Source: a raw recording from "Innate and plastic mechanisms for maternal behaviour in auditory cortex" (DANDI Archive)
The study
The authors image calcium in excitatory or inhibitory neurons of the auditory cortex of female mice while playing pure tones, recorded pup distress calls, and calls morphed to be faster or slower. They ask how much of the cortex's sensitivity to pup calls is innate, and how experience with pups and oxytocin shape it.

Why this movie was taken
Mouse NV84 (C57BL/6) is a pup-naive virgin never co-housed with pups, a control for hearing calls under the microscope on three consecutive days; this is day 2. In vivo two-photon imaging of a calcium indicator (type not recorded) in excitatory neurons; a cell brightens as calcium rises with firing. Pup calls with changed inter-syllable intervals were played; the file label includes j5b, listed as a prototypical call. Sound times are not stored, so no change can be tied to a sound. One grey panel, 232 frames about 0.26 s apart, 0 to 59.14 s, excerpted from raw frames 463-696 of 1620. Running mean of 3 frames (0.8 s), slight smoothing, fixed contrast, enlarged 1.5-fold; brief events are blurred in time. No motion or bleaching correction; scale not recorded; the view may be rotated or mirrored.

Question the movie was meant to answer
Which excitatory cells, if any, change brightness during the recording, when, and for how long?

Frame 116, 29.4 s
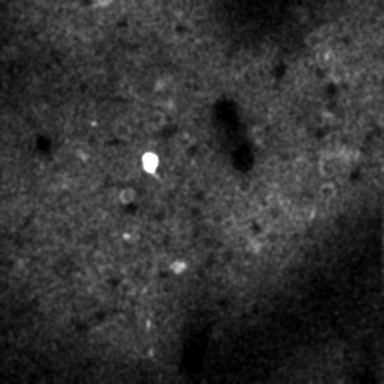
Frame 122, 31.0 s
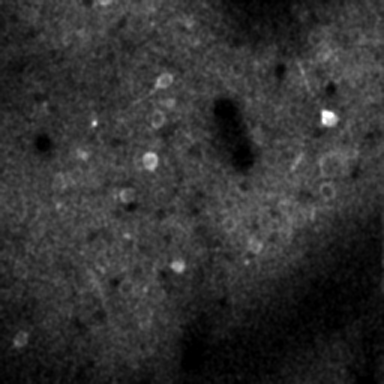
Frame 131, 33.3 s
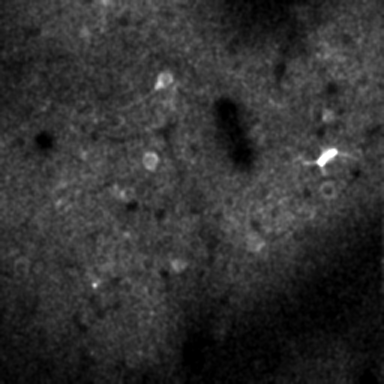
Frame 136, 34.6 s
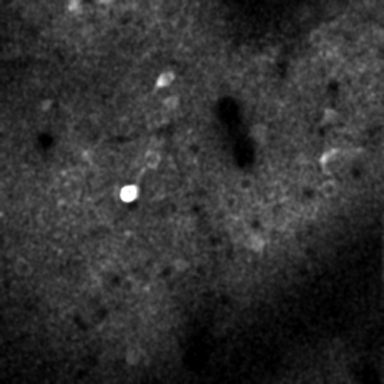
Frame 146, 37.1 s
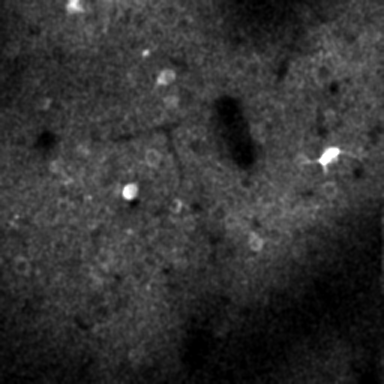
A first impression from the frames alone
Somata start bursts as a sharp ring and decay as a filled disk, suggesting delayed and slower nuclear calcium. Seen: at 50.7 s, on the rising phase, the second ringed soma is a crisp ring with a dark nucleus. At 54.0 s it is no brighter, yet its interior is grey and almost uniform; by 57.3 s it is a thin ring with a dark centre again. The filled look also appears at 31.0 s, after the saturating burst at 29 s, and in the first ringed soma at 52-54 s, after its long active period. Glare cannot explain a filled centre at these moderate brightness levels. Known: nuclear calcium can follow cytosolic calcium with a delay and clear more slowly, and it links firing to transcription. Inference: a small nuclear indicator pool may be reporting nuclear calcium after strong bursts, which would go beyond the notes' explanation by saturation.

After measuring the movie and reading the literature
Neuron's core lights up after its rim
In two nerve cells of one mouse's auditory cortex, the outer ring of the cell body brightened slightly before its centre during bursts, so the cell looked like a ring on the way up and a filled disc on the way down.

The tests that would settle the cause, unaveraged raw frames and a nuclear marker, could not be run. What follows is a pattern, with its cause inferred.

A pyramidal cell holding calcium dye in its cytoplasm usually looks like a ring around a dark nucleus. The first reader saw two such cells start bursts as a crisp ring and end them as a filled disc, and suggested delayed, slower nuclear calcium.

The pattern is real in 2 of the 8 somata measured here. In the upper one, at 50.7 s (f199) rim was 909 and centre 354 above baseline; 2.6 s later in the same burst, rim was 884 and centre 933. At matched rim the centre was brighter on the fall in 19 of 19 pairs and 6 of 6 bursts. The late region is a disc inside the ring (1.34 at the centre, 0.96 at the outer rim). The lower soma agrees (9 of 9 pairs, only 5 distinct fall frames), but drift contributes there. Clipping is not the main cause and motion is unlikely in the upper soma, though axial motion is not excluded. A symmetric 3-frame mean cannot alone create a one-sided lag, but it blurs steep onsets, so the 0.1-0.3 s estimate, near one frame, is an order of magnitude.

Several results go against a wide claim. Decay constants of rim and centre are similar, so slower clearance is not shown. A soma without a visible nucleus shows no lag here but some in the sister movie (1.26), and half-rim controls reach 1.14. The derivative method finds almost no lag for the upper soma in the sister movie (0.02 s), where the ring-to-disc change is plain to see but few unclipped rising frames remain. In the rough survey, centre exceeded control in 19 of 21 measurements in this mouse, with controls often below 1, and in only 4 of 10 in two other mice.

The best explanation, about 65% and for these two cells only, is a small nuclear pool of dye following cytoplasmic calcium. Late calcium above or below the nucleus, or different sensor kinetics, remain possible.

The record says nothing on this, and the paper could not be opened. The nearest result I opened shows later, slower nuclear calcium in heart cells (PMC4405540); cultured hippocampal neurons showed no measurable delay (PMC1950097). What is left as new is a small case in two cortical neurons in vivo, of a kind already known.

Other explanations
1. Display clipping or glare: not the main cause; matched frames are nearly unclipped at equal rim.
2. Averaging and excerpting: the 3-frame mean is symmetric and linear, so cannot by itself create a one-sided lag, but a steep onset mixes dark and bright frames, so 'matched brightness' is of averages and raw-detector saturation cannot be checked. Slower rises show a smaller difference. About 5-10%. It is a single optical plane as far as recorded, and choice of the excerpt does not create a loop.
3. Motion: same-burst shifts are 0.7 px or less, background similarity 0.703 v 0.693, ratio change unrelated to shift (r 0.02). Against this, over all pairs the x shift averages 0.86 px in size with a +0.38 px bias; the 10 pairs shifted under 0.7 px still give centre 1.47 times brighter on the fall. Axial motion is not excluded. About 5-10%, more for the lower soma.
4. Late cytoplasmic calcium above or below the nucleus, blurred into the centre: about 10-15%; the sister-movie loop in a soma without visible nucleus favours some general centre-late effect.
5. Different sensor binding kinetics in the nucleus: about 10%, not separable here.

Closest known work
Nearest, PMC4405540 (passages opened): in neonatal mouse cardiomyocytes, electrically evoked nuclear calcium transients peak later and fall more slowly than cytoplasmic ones and derive from the cytoplasm. Same: a lagging nucleus. Differs: heart cells, in vitro, fast line scan. What is left as new: a rim-first, centre-late pattern in two cortical neurons in vivo during ongoing activity.
PMC1950097 (passages opened): cultured hippocampal neurons; no measurable delay across the nuclear envelope at 11.6 Hz, and near-synchronous burst-evoked signals at 0.6 Hz. Same compartments, opposite on delay.
PMC9699699 (passages opened): GCaMP accumulates in nuclei of cortical neurons in vivo, and nucleus-filled cells have slower on/off rates; compares cells, not centre and rim of one cell, in the passages read.
PMC8060029 (passages opened): in vivo GCaMP6 with ring ROIs; no centre signal in the passages read.
PMC3752646 and PMC6664352: opened, no relevant nuclear measurement found. PMC10765503 (not opened): in-phase cytosolic and nuclear circadian rhythms, far slower.

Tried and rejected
Slower clearance: decay constants show no consistent difference. Derivative lag: 0.09 s in the two main somata, but 0.02 s (control 0.04 s) for the upper soma in the sister movie, disagreeing with the ratio test. Soma with no visible nucleus as a negative control: clean in this movie, failed in the sister movie. Another partly ringed soma (80,164) gave 1.19 with lag 0.05 s and no gain in fit, and 1.16 with 0.01 s. Automatic centring placed some centres badly, so the 31-soma survey is rough. Fall/rise 0.77 at 12-20 px (n=4) is unexplained, probably dendrite or background. Searches found no direct in vivo match.

